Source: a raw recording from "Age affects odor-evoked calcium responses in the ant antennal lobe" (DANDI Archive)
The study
The authors image calcium in the antennal lobe of living clonal raider ant workers (Ooceraea biroi) given general odorants, alarm pheromones or paraffin oil solvent, to ask whether odour coding differs between ants about two weeks old (nurse-like) and two months old (forager-like).

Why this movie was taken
It is one of many recordings across ages, odours, concentrations and ants, not chosen for what it shows. A 60-day-old worker received 48% ethylpyrazine, a general odorant, triggered from 2.4 to 7.4 s. GCaMP6s in Orco-positive olfactory sensory axons brightens when calcium rises. Right antennal lobe; up is lateral, right anterior, though the picture may be rotated or mirrored. Two-photon; 40 volumes, 1.21 s apart, 0 to 47.18 s; 0.385 µm per pixel. Top: mean of 4 planes 25-70 µm deep; bottom: 85-130 µm. Left: fluorescence, contrast fixed per row. Right: dF/F against the first 3 volumes (dark grey no change, brighter a rise, black a fall). Only 8 of 33 planes are used, so some glomeruli are missed. Planes are aligned in x and y only: depth motion can cause flicker or mottling, and bleaching slow dimming.

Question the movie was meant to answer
Does calcium in the sensory axons change around the odour stimulus, and if so where, when and for how long?

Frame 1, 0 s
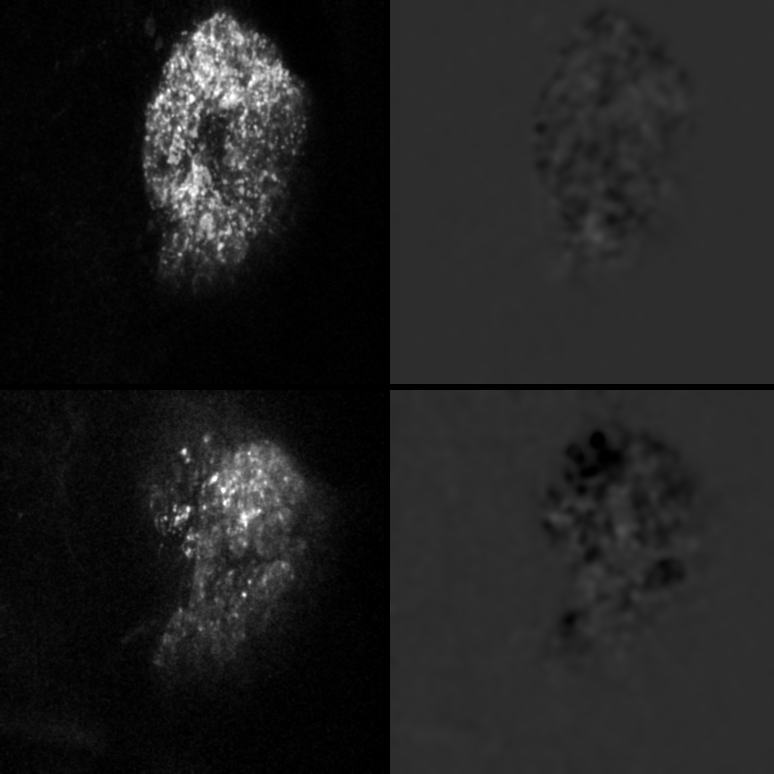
The antennal lobe is the ant's first olfactory relay, where axons of olfactory sensory neurons from the antenna end in glomeruli and synapse onto projection neurons and local interneurons. In insects generally, neurons expressing the same odorant receptor converge on the same glomerulus, so an odour is represented by which glomeruli are active. Each receptor works with the co-receptor Orco as a cation channel. When odorant opens it, the neuron depolarises and spikes, and calcium enters its terminals and drives transmitter release. GCaMP6s reports that presynaptic calcium here, and the experiment asks which terminals ethylpyrazine recruits in this old, forager-age worker.

The odour has not yet been triggered, so the axons are at rest. Their resting GCaMP6s fluorescence fills the shallow lobe with densely packed terminals around a core poor in labelled axons, which probably holds processes of other neurons or tracts. Labelling is sparser and dimmer deeper down, partly because light scatters. No glomerulus stands out as active. The deep lateral cluster and a few smaller patches lie below their own three-volume baseline, so they were brighter in the next volume or two; that could be spontaneous firing, but tissue shifting in depth is as likely.

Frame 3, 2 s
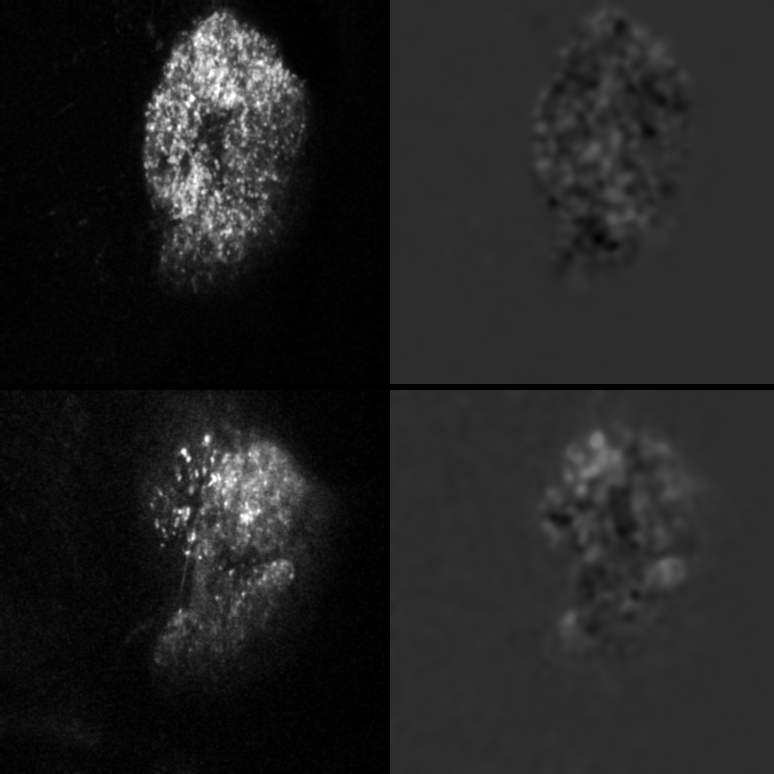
The brain most likely shifts in depth here, bringing different axons into the imaged planes, rather than the sensory neurons answering the odour. Between the first two volumes the lobe hardly changes. In the third, deep lateral axon profiles sharpen into separate puncta, thin fibres appear below them, and two small deep patches brighten while neighbouring terminals dim. The shallow neuropil changes texture at the same moment and fades at its medial end. Calcium entry into one receptor's terminals should brighten a compact glomerulus without redrawing the anatomy around it.

This volume falls almost at the 2.4 s trigger, and odour still has to reach the antenna, so a very early response in the two patches is unlikely but not excluded. It is also one of the three baseline volumes, so the deep deficits at 0 s were mostly this change in reverse. Later brightening there will be measured against a raised baseline.

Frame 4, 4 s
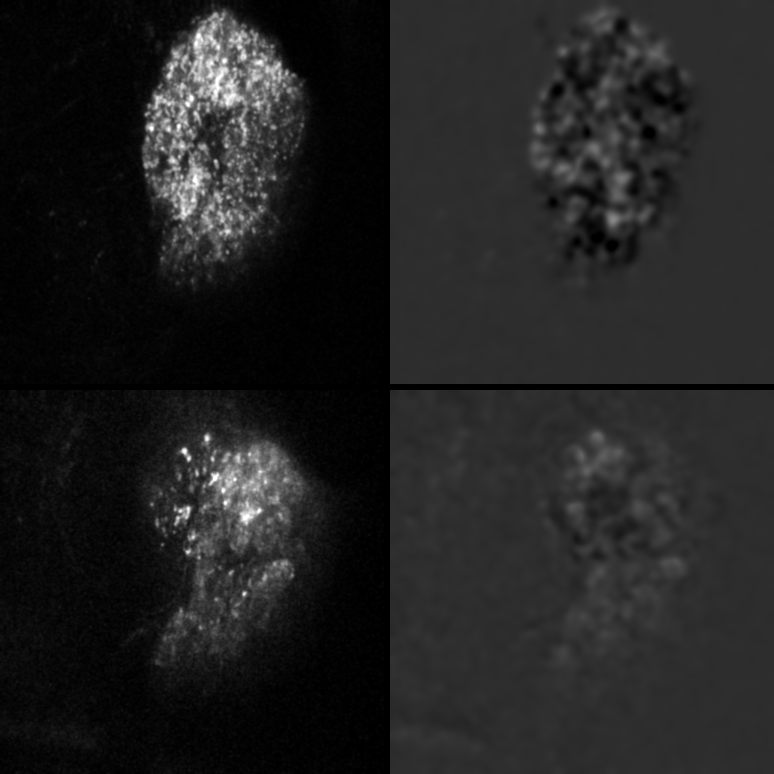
About a second after the odour trigger, the sensory axons show no clear calcium response in the sampled planes. The two deep patches that brightened at 2 s have weakened, although the odour valve is now open. Terminals driven by ethylpyrazine should have kept loading with calcium, and GCaMP6s is slow to dim, so their fading makes an early response less likely and favours tissue movement.

The deep medial neuropil is slightly and diffusely brighter, but no patch there has the compact outline of a recruited glomerulus. In the shallow lobe, rises and falls lie side by side more strongly than before, while the terminals keep nearly the same overall brightness. Bright axon profiles moving slightly against their baseline positions would produce this; the medial end stays below baseline, probably because it is still displaced in depth.

The odour may not have reached the antenna in full, and a weak response or one in an unsampled glomerulus would be missed.

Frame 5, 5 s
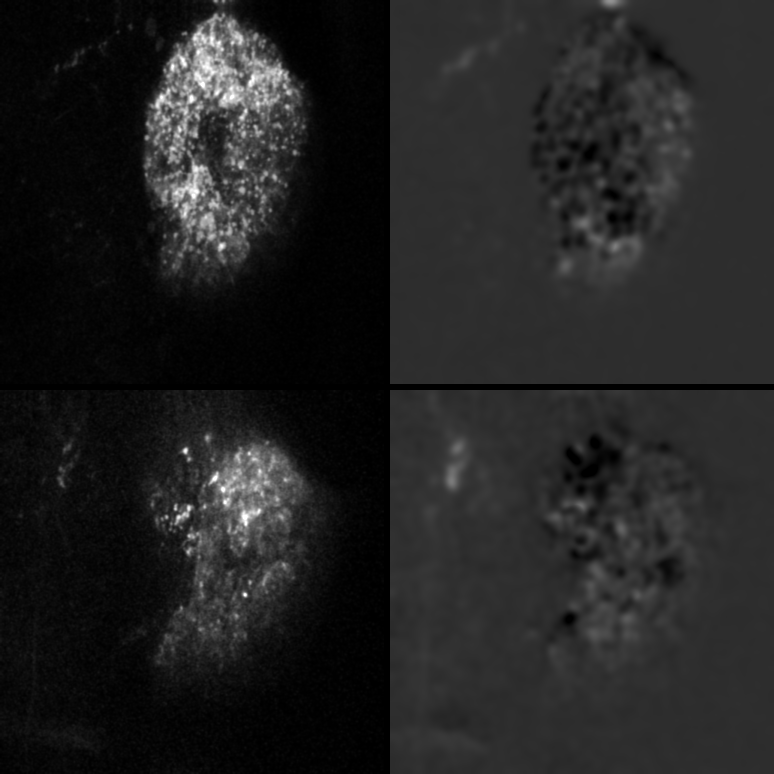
The brain has moved again, this time back toward its starting depth and probably slightly beyond it, and this movement hides whatever the sensory axons are doing about 2.4 s after the odour trigger. The axon-poor core opens again to about its 0 s darkness, and many deep lateral axon profiles drop out as they were at 0 s, so this is mainly the 2 to 4 s shift in reverse. The overshoot shows outside the lobe, where a beaded strand beside the shallow lobe, another beside the deep one and a bright spot at the lobe's lateral tip come into view together. Calcium entry through Orco channels could not produce these anatomical changes. The ant may be moving or its muscles pulling on the brain, perhaps in reaction to the odour, but one coincidence cannot show that.

The shallow medial end flips from below to above baseline, with a small rounded patch at its edge that could be a glomerulus. Recruited terminals should stay bright there while odour continues; tissue displaced into the planes is the likelier reading for now.

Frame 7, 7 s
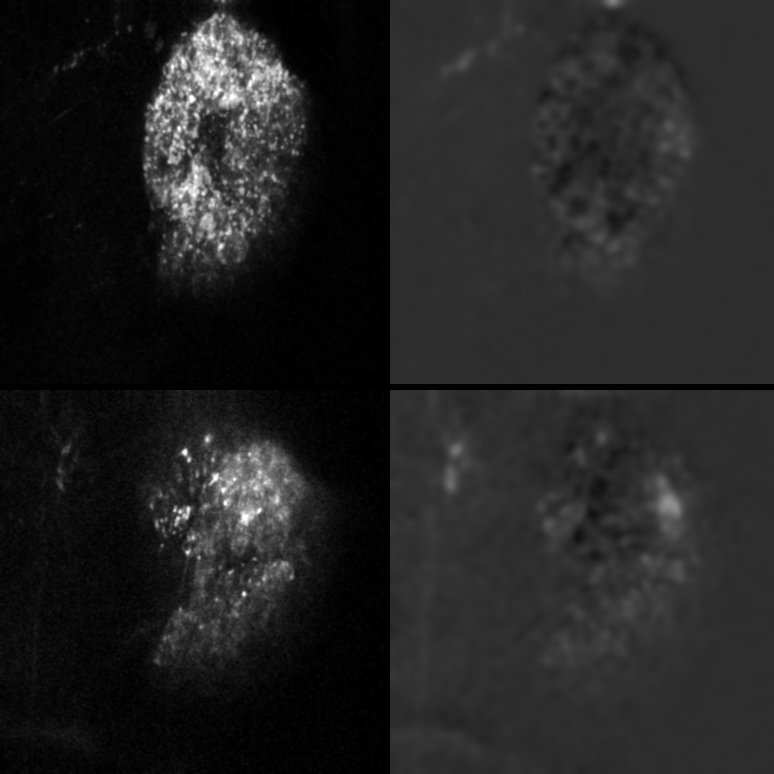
Axons in one small region of the deep lobe probably now respond to ethylpyrazine. A compact patch at its anterior edge begins to brighten at 6 s and is clearly brighter at 7 s, about 40% above baseline, some 5 s after the trigger and just before the odour ends. Its growth over two volumes, confined to about one glomerulus-sized area, fits calcium building up in terminals sharing a receptor. The late onset could reflect odour delivery, weak drive or GCaMP6s kinetics.

Meanwhile the deep lobe returns almost to the depth it had between 1 and 4 s: the deep lateral axon profiles reappear and the shallow mottling softens. At that same depth the patch was absent before, so its brightening now is hard to explain by displacement and favours calcium. The match is not perfect, because the strands outside the lobe remain visible, and a dim lobe edge is easily brightened by a small residual shift.

The shallow medial patch fades with odour still on, supporting displacement there. Faint, diffuse brightening in the deep medial neuropil remains ambiguous.

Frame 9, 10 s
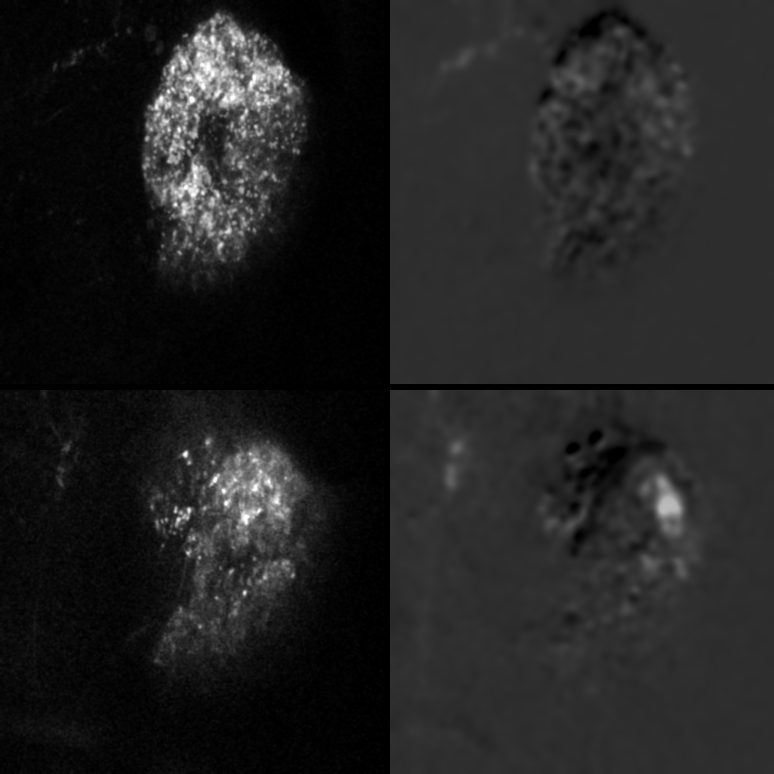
Calcium is very probably still high in the deep anterior terminals, which now look like a genuine ethylpyrazine response. Their patch brightens to about 60% above baseline by 8 s and only slightly more by 10 s, so the rise is slowing about 2.3 s after the valve closed. Outlasting the odour fits GCaMP6s's slow decay, but lingering odorant or continued firing could also contribute.

The brain shifts again between 8 and 10 s: the shallow lobe's lateral rim and the deep lateral axon profiles drop below baseline, and the bright spot at the lateral tip disappears. The patch keeps its place and compact, elongated outline through this, making displacement a poor explanation. It may be one glomerulus or two adjoining ones.

The diffuse deep medial brightening breaks up with the shift, which favours movement there. Elsewhere the sampled terminals show no comparable response, so visible recruitment is sparse even at this high concentration.

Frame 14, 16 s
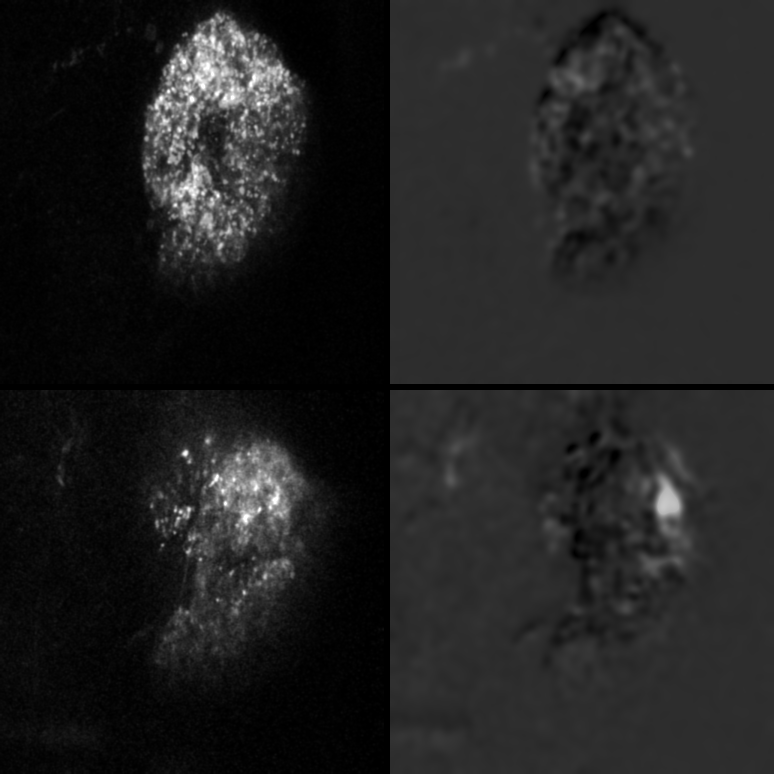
Calcium probably stays high in the deep anterior terminals more than 8 s after the valve closed, with no sign of decay. Their patch gains a little more by 11 s and then holds roughly steady, ending at 16 s somewhat brighter and larger than at 10 s, near 80% above baseline against about 65%. Its centre is still within the display range, so a decay there would show. GCaMP6s usually decays within a few seconds, so slow sensor decay alone is not enough. Odorant lingering on the antenna at this high concentration, or sensory neurons that keep firing, would explain the plateau better.

A lasting change in the brain's depth could also hold the patch bright, so I am less certain than at 10 s. Against that, the strand outside the lobe fades and the shallow medial end dims and partly recovers, while the patch holds steady.

The faint area just medial to the patch flickers, so a second weak response is unproven. The deep medial neuropil slips below baseline, ending its apparent brightening; no other sampled terminals clearly join in.

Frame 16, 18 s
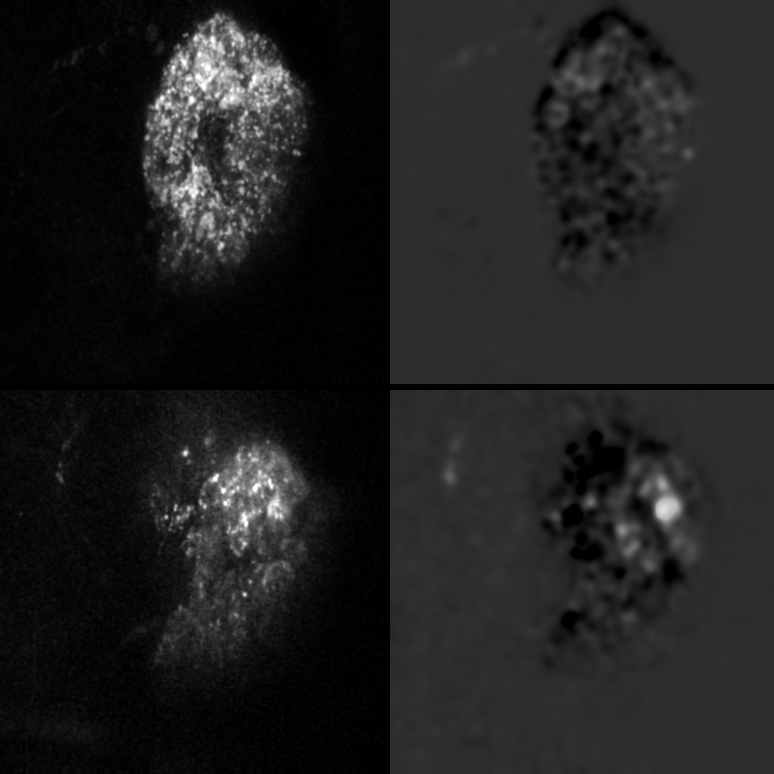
Calcium probably remains high in the deep anterior terminals about 11 s after the valve closed, even though the brain shifts in depth again. The patch barely changes from 16 to 17 s. By 18 s many deep lateral axon profiles have dropped out, the shallow axon-poor core opens wider and the shallow rim falls below baseline. Through this the main patch stays bright and becomes rounder, while its tapering lateral tip separates into weaker spots beside it. These lateral terminals had brightened along with the patch and keep about the same signal, so they probably belong to the same response, perhaps a second adjoining glomerulus, and only the outline is redrawn by the shift.

A shift with similar signs at 5 s came before the patch appeared, which argues that displacement alone does not create it.

The bright ring of small spots posterior to the patch does arrive with the shift, so it is more likely displaced terminals than a newly recruited glomerulus. The faint area just medial to the patch largely gives way to a loss below baseline, which weakens the case for a second response there.

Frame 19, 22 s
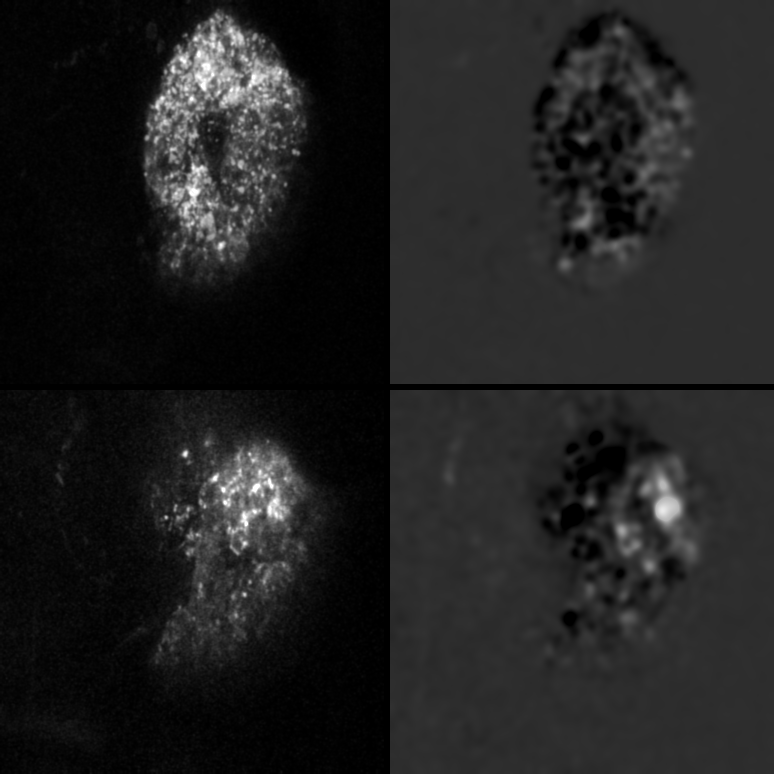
Calcium in the deep anterior terminals probably still has not recovered more than 14 s after the valve closed, but the brain stays displaced, so movement may be holding up part of this signal. The patch keeps its place and brightens a little further, from about 70% above baseline at 18 s to about 90% at 22 s, while the deep lateral axon profiles that dropped out do not return. A single odour-evoked transient should be decaying by now, so this small gain needs continued drive, such as lingering odorant, or a creeping change in depth.

The weaker terminals just lateral to the patch brighten gradually in step with it. They were above baseline before the shift, so they are probably part of the same response, with the latest gain as open to displacement as the patch's own.

The shallow lobe continues to move: its axon-poor core darkens and lengthens, losses deepen around it, and the medial end rises above baseline by 22 s, with a small elongated spot beside it, as the strands outside the lobe fade. These mixed changes do not suggest a newly recruited glomerulus.

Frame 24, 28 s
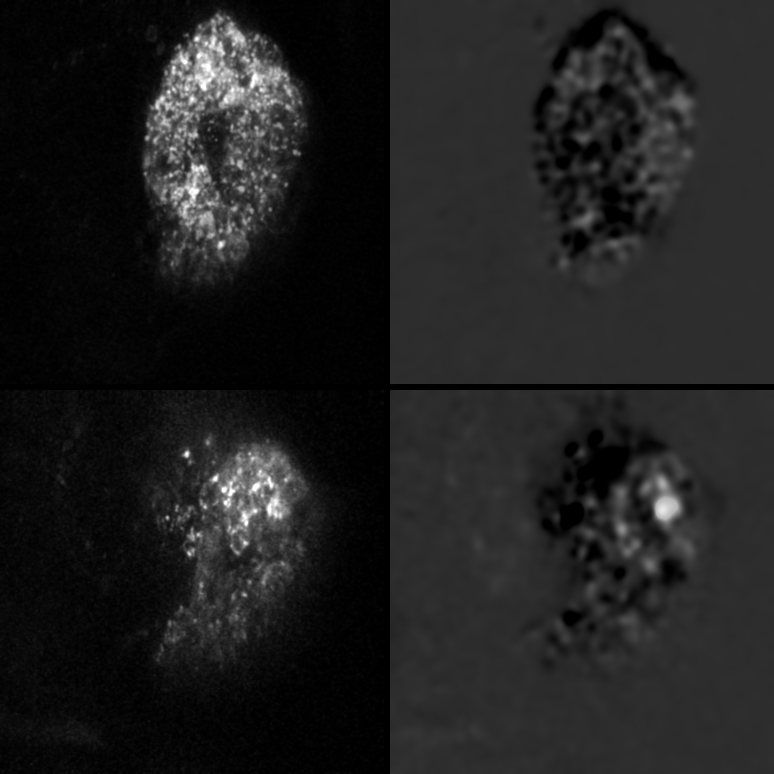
Calcium in the deep anterior terminals may still be high more than 20 s after the valve closed, but a lasting displacement of the brain now explains the persistence about as well. The patch stays in place and is slightly dimmer at 28 s than at 22 s, a change no larger than its fluctuation from volume to volume. Its bright centre is compressed by the display but not clipped, so no large decay is being hidden there. Meanwhile the deep lateral axon profiles remain missing, so the tissue has not returned to its baseline depth.

The weaker terminals just lateral and posterior to the patch fade slightly by 28 s, along with the strand outside the deep lobe. Fading together with a structure outside the neuropil favours a small further shift over the end of a response.

In the shallow lobe, losses spread along the lateral rim while the core stays open, again fitting displacement. No new glomerulus is recruited. The evidence for a response still rests mainly on the patch's compact rise between 6 and 10 s, rather than on this long plateau.

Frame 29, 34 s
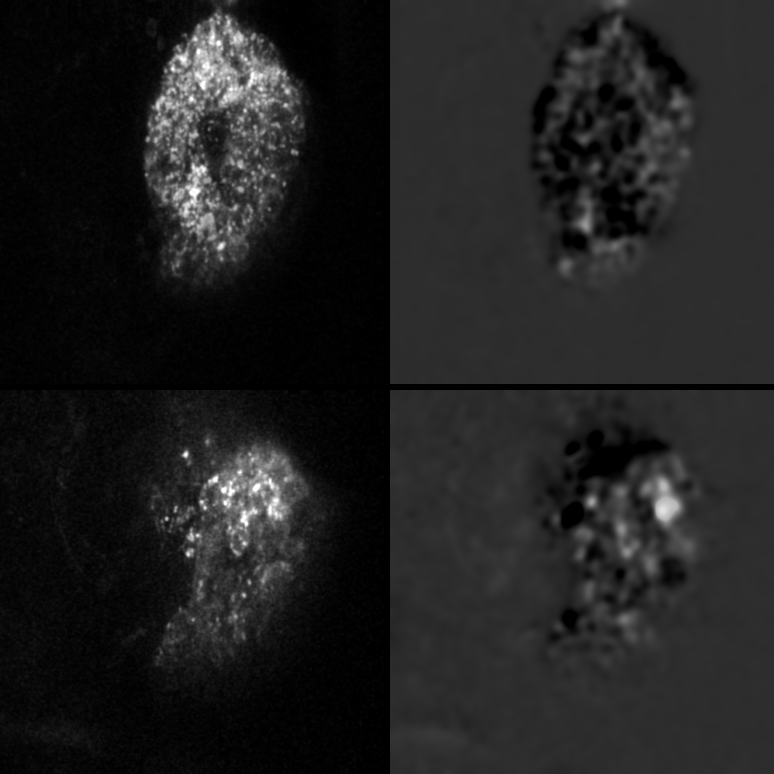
Calcium in the deep anterior terminals is probably still above baseline about 26 s after the valve closed, and one more shift of the brain slightly favours that over displacement alone. By 34 s tissue at the shallow lobe's lateral tip comes back into view and a thin fibre shows faintly beside the deep lobe, while many deep lateral axon profiles stay missing. A similar set of signs at 5 s came without the patch, whereas now the patch holds its place and dims little, if at all. The two displacements need not match in depth, so this is support rather than proof.

The terminals just lateral to the patch brighten again slightly from about 29 s and now nearly merge with it. Coming this long after the odour, and alongside small brightenings elsewhere in the deep neuropil, this extra gain is more likely shifted tissue than a renewed response.

A small elongated spot near the shallow lobe's medial end, present since about 22 s, is brighter now but fluctuates strongly from one volume to the next. It lies among losses and showed faintly in the 5 s shift, so movement is the likelier cause there too, though spontaneous firing is possible.

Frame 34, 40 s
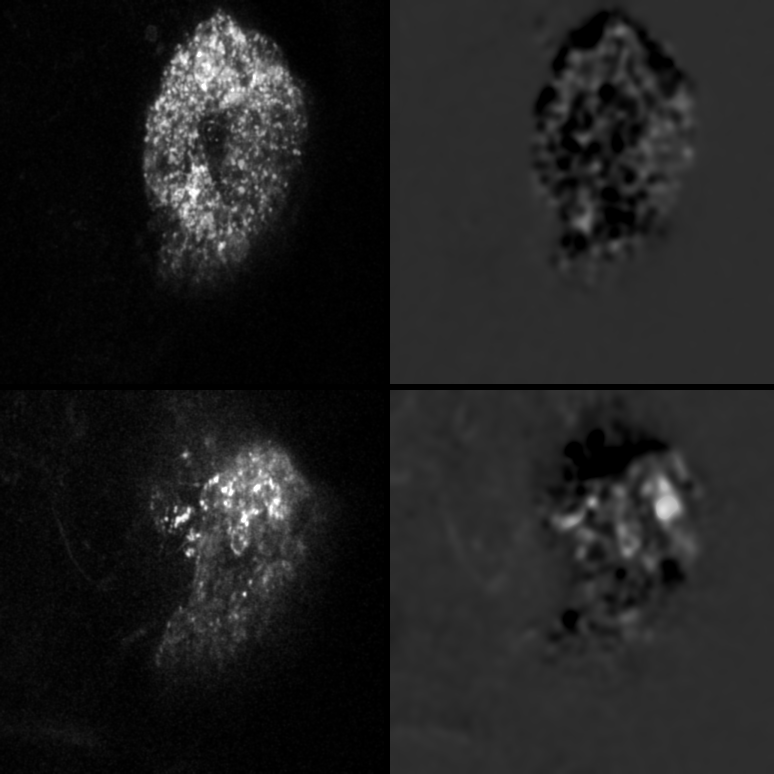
Calcium in the deep anterior terminals may still be above baseline almost 33 s after the valve closed, but the brain goes on creeping in depth, so the plateau cannot be timed as a response. The patch keeps its place and nearly its full brightness, joined to the weaker terminals lateral to it, with at most a slight dimming from about 38 s.

The clearest change is in a cluster of axon puncta at the deep lobe's posterior edge. A profile there that had been missing since the earlier shifts fills in from 36 s, and by 40 s neighbouring puncta form a bright group about 40% above baseline. So late an onset makes a direct odour response unlikely. The thin fibre outside the lobe sharpens over the same seconds, while tissue at the shallow lobe's lateral tip disappears and the shallow medial end sinks back toward baseline, so displaced axons could explain it. Yet the deep lateral profiles nearby stay missing throughout, and a shift that brought only these puncta past their starting brightness would be selective. Spontaneous firing in those axons is about as likely.

